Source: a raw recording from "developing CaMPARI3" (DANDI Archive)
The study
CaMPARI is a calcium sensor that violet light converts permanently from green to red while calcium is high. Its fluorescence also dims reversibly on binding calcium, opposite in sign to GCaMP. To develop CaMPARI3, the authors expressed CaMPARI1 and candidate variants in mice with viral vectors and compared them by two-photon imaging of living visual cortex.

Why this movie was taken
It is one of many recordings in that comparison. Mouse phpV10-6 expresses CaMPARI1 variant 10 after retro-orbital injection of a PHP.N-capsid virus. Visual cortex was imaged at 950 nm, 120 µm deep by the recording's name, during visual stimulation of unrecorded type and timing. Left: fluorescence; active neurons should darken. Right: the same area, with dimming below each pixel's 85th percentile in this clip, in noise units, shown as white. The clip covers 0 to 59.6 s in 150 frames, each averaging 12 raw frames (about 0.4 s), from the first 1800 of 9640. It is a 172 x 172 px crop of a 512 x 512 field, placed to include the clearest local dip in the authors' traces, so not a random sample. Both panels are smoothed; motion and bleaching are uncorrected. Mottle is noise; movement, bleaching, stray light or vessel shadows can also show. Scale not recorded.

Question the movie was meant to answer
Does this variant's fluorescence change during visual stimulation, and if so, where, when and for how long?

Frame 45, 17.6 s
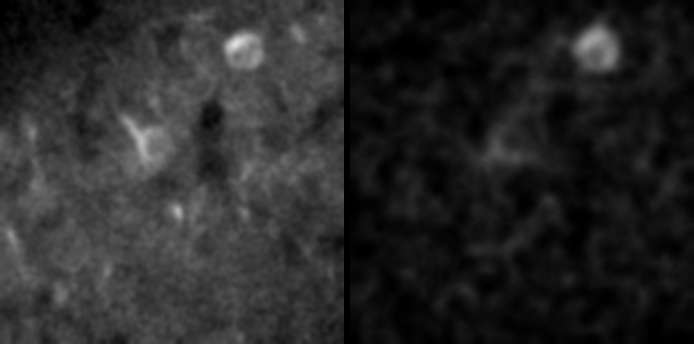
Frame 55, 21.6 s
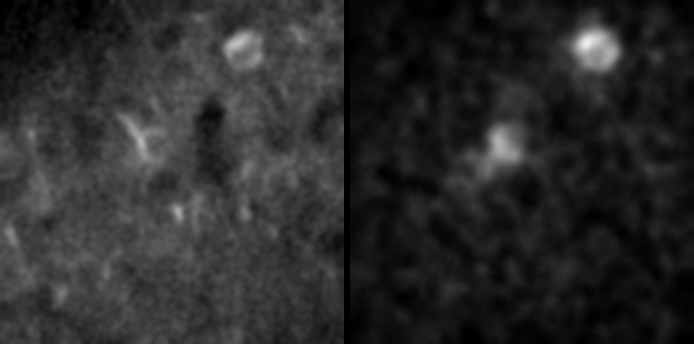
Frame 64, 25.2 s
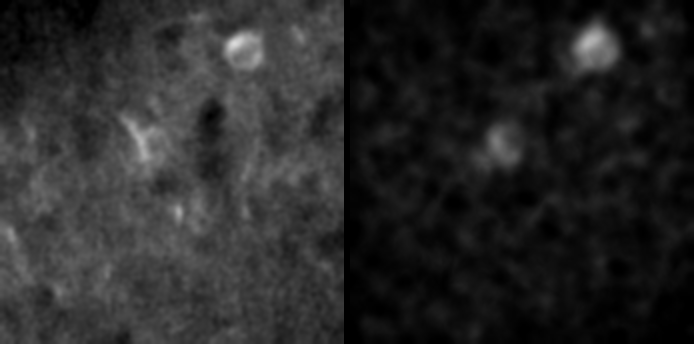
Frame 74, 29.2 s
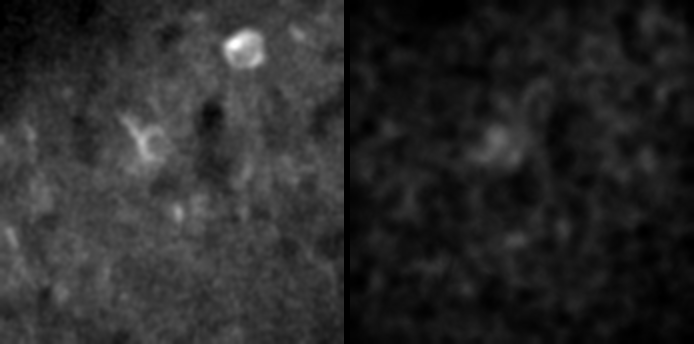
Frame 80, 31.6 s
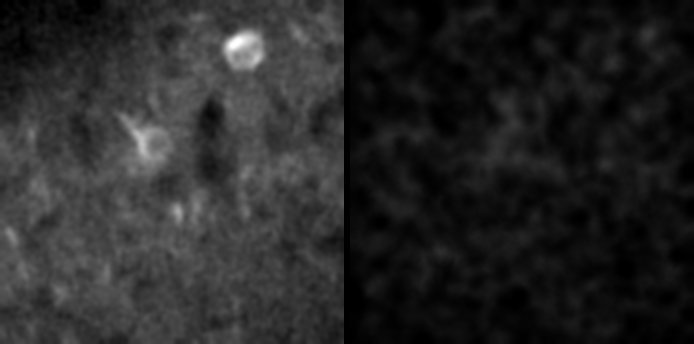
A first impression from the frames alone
Two cells of very different brightness lose nearly the same fraction (about 60%) together and recover fully. Seen: both somata fade from about 15.6 s, ease near 20.4 s, are dimmest at 23 to 24 s, and have regained their contrast by about 35 s, while fine structures stay in place. Known: dimming with calcium is the sensor's expected sign. Inference: the shared time course implies common drive (stimulus, arousal or local network). The matching depth despite unequal expression suggests either similar calcium loads or both cells nearing this variant's dimming ceiling; in the second case peak calcium is underestimated. Acidification of active cells could add to the dimming, because fluorescent proteins are often pH sensitive.

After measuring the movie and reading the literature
Two neighbouring neurons dim together; equal depth unproven
Two neighbouring nerve cells in mouse visual cortex dimmed together in one event of about ten seconds and recovered, as expected if calcium rose in both, but the claim that they lost the same fraction of light depends on how much background is subtracted, and nothing shows that the sensor had hit its limit.

CaMPARI darkens when calcium rises, so two cells fading together suggests two neurons active together. No calcium-insensitive control, stimulus log or full-length trace was available, so cause and drive remain inferred.

What is seen: both named cells (2 of 2), in one deep event, fade from about 16 s, ease near 20 s, are darkest at 23.6 and 24.0 s, and return to their pre-event level, the bright cell A by 28 s and its neighbour B by about 33-35 s. Forty regions without cells show no such dip. Tissue moved at most about 0.13 raw pixel, and a process lying against B keeps its contrast (141 before, 139 during) while the soma nearly vanishes. Averaging and smoothing did not make the dip, but the crop was chosen for the clearest dip, so its frequency cannot be judged.

The headline number is weaker. With all local neuropil subtracted, A loses 54% and B 59% (50-72% by region choice). A cell body displaces neuropil, so the true background is unknown; published CaMPARI2 work subtracted 0.6 of it. With less subtraction A loses clearly more, for example 35% against 24%. Depths agree at two of four troughs and differ at two.

A sensor ceiling is poorly supported. Parent CaMPARI1 changes 5.9-fold in vitro, which by my reading allows about 85% dimming, and none of 8 other variant-10 somata stops at this floor. Against my reading, no other variant-10 cell lost more raw signal than A, and variant 10's own range was not found. A ceiling is disfavoured, not excluded.

Shared activity is better supported: A and B co-vary at r = 0.84 after the event and 0.77 with the whole-field signal removed. Yet this is one pair in one clip; elsewhere 7 of 15 pairs co-vary and 8 do not. I put common drive at about 70%. Its identity is open. A published protocol of forty 8 s trials would fill 9600 of the 9640 frames, and three other movies show an 8 s field rhythm, but this one does not. First troughs near 19-20 s in three recordings hint at a fixed stimulus order, noticed afterwards in selected cells. Arousal or anaesthetic state remains possible.

The record holds metadata only, and no CaMPARI3 paper was found. Activity-linked CaMPARI dimming in visual cortex is already published (PMC9871923). What is left is one ordinary example with variant 10.

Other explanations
1. Both cells at the sensor's dimming ceiling (about 6%). Decisive test (variant 10 in vitro ratio, dips over all 9640 frames) not runnable. For: similar contrast loss at 23-24 s; and no other variant-10 cell exceeds A's raw loss (with offset 200: A 0.36, 694 c2 0.34, 694 c3 0.31, but B 0.23) [16], so the 'deeper dips elsewhere' refutation was not cleanly met. Against: depths differ at 2 of 4 troughs [16]; 0 of 8 other variant-10 somata stop at that floor [12]; parent CaMPARI1 has in vitro dF/F 5.9 [27], which, if referred to the calcium-bound state (my inference), allows about 85% loss. The V17 cell's 78% loss [12] is another variant and says little.

2. Similar calcium loads (about 35%). Fits full subtraction; with partial subtraction A loses more than B [10].

3. Movement or focus shift (about 2%). Against: shifts, correlation, process, control regions [8, 16, 32].

4. Bleaching or source drift as the event (about 1%). The early decline is shared with neuropil, but the cell dips recover and neuropil does not [8, 29].

5. Acidification as main cause (about 5%). Untested; could add to calcium.

6. Field-wide or haemodynamic modulation as the main event (under 3%). Against: control regions do not dip, and partial correlation stays 0.77-0.79 [32]. For a minor share: both cells follow the field after 34 s (r 0.63 and 0.52 [32]; 0.70 and 0.59 with cells included [10]).

7. Chance overlap of two slow signals (about 30%, the complement of common drive). Shift tests on a 60 s clip are weak, and one control pair of 516 reached 0.69 after 34 s [32].

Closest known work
Nearest: PMC9871923 (opened, passages [17, 22, 26, 28]). CaMPARI1 and CaMPARI2 dynamic recording in V1 at 950 nm, 30 Hz, 512x512; dimming with calcium measured as negative dF/F0 during gratings; the Fig. 4A caption mentions example traces. Same: sensor family, region, method, sign. Differs: local viral injection, lightly anaesthetised mice, no variant 10; no pairwise depth match or ceiling in the passages read. Left as new: only that variant 10, given systemically, shows such a dip in 2 cells of one clip.

PMC6202339 (opened, passages [18, 21, 27]): CaMPARI1 dF/F 5.9, Kd 134.7 nM, koff 0.29 per s; in vivo neuropil correction r = 0.6, which bears on the 60% figure. Partial saturation at rest suggested for a high-affinity CaMPARI2 variant. No variant 10.

PMC10570384 (opened, keyword passages [31]): CaMPARI labelling across cortex; mentions dynamic recording as possible.

PMC5030095, PMC7591255, PMC6557841, PMC5519560 (search results only, not opened [19, 20, 30]): locomotion-modulated interneurons, cell-type-specific synchrony and coherent neuropil in mouse V1; other calcium sensors.

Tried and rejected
- Motion, focus, bleaching, clipping as cause of the dip: rejected [8, 10, 16]; 40 control regions show no dip [32].
- Field-wide signal as the source of A-B synchrony: rejected as the main source (partial r 0.77-0.79) [32].
- Processing: the right panel's per-pixel 85th-percentile baseline was not used. Temporal smoothing cannot create the dip; repeating it changes the minima only from 0.451 to 0.456 (A) and 0.401 to 0.426 (B) [32]. Crop and excerpt were chosen for the clearest dip, so the presence of a dip is selected, and frequency or typical depth cannot be estimated.
- A fixed floor across cells: not found [12].
- 8 s locking in this movie: not found, though the same test finds it in three others [25].
- Fixed schedule across recordings: suggestive only. 699 A with 694 c2 r 0.63, with 685 c2 r 0.60 [29]; selected cells, slow events. 699 A with 694 c4 (0.22) and c5 (0.47) did not beat shifts at 0.05 [29].
- The process as part of B: it does not dim [16]; ownership unresolved.

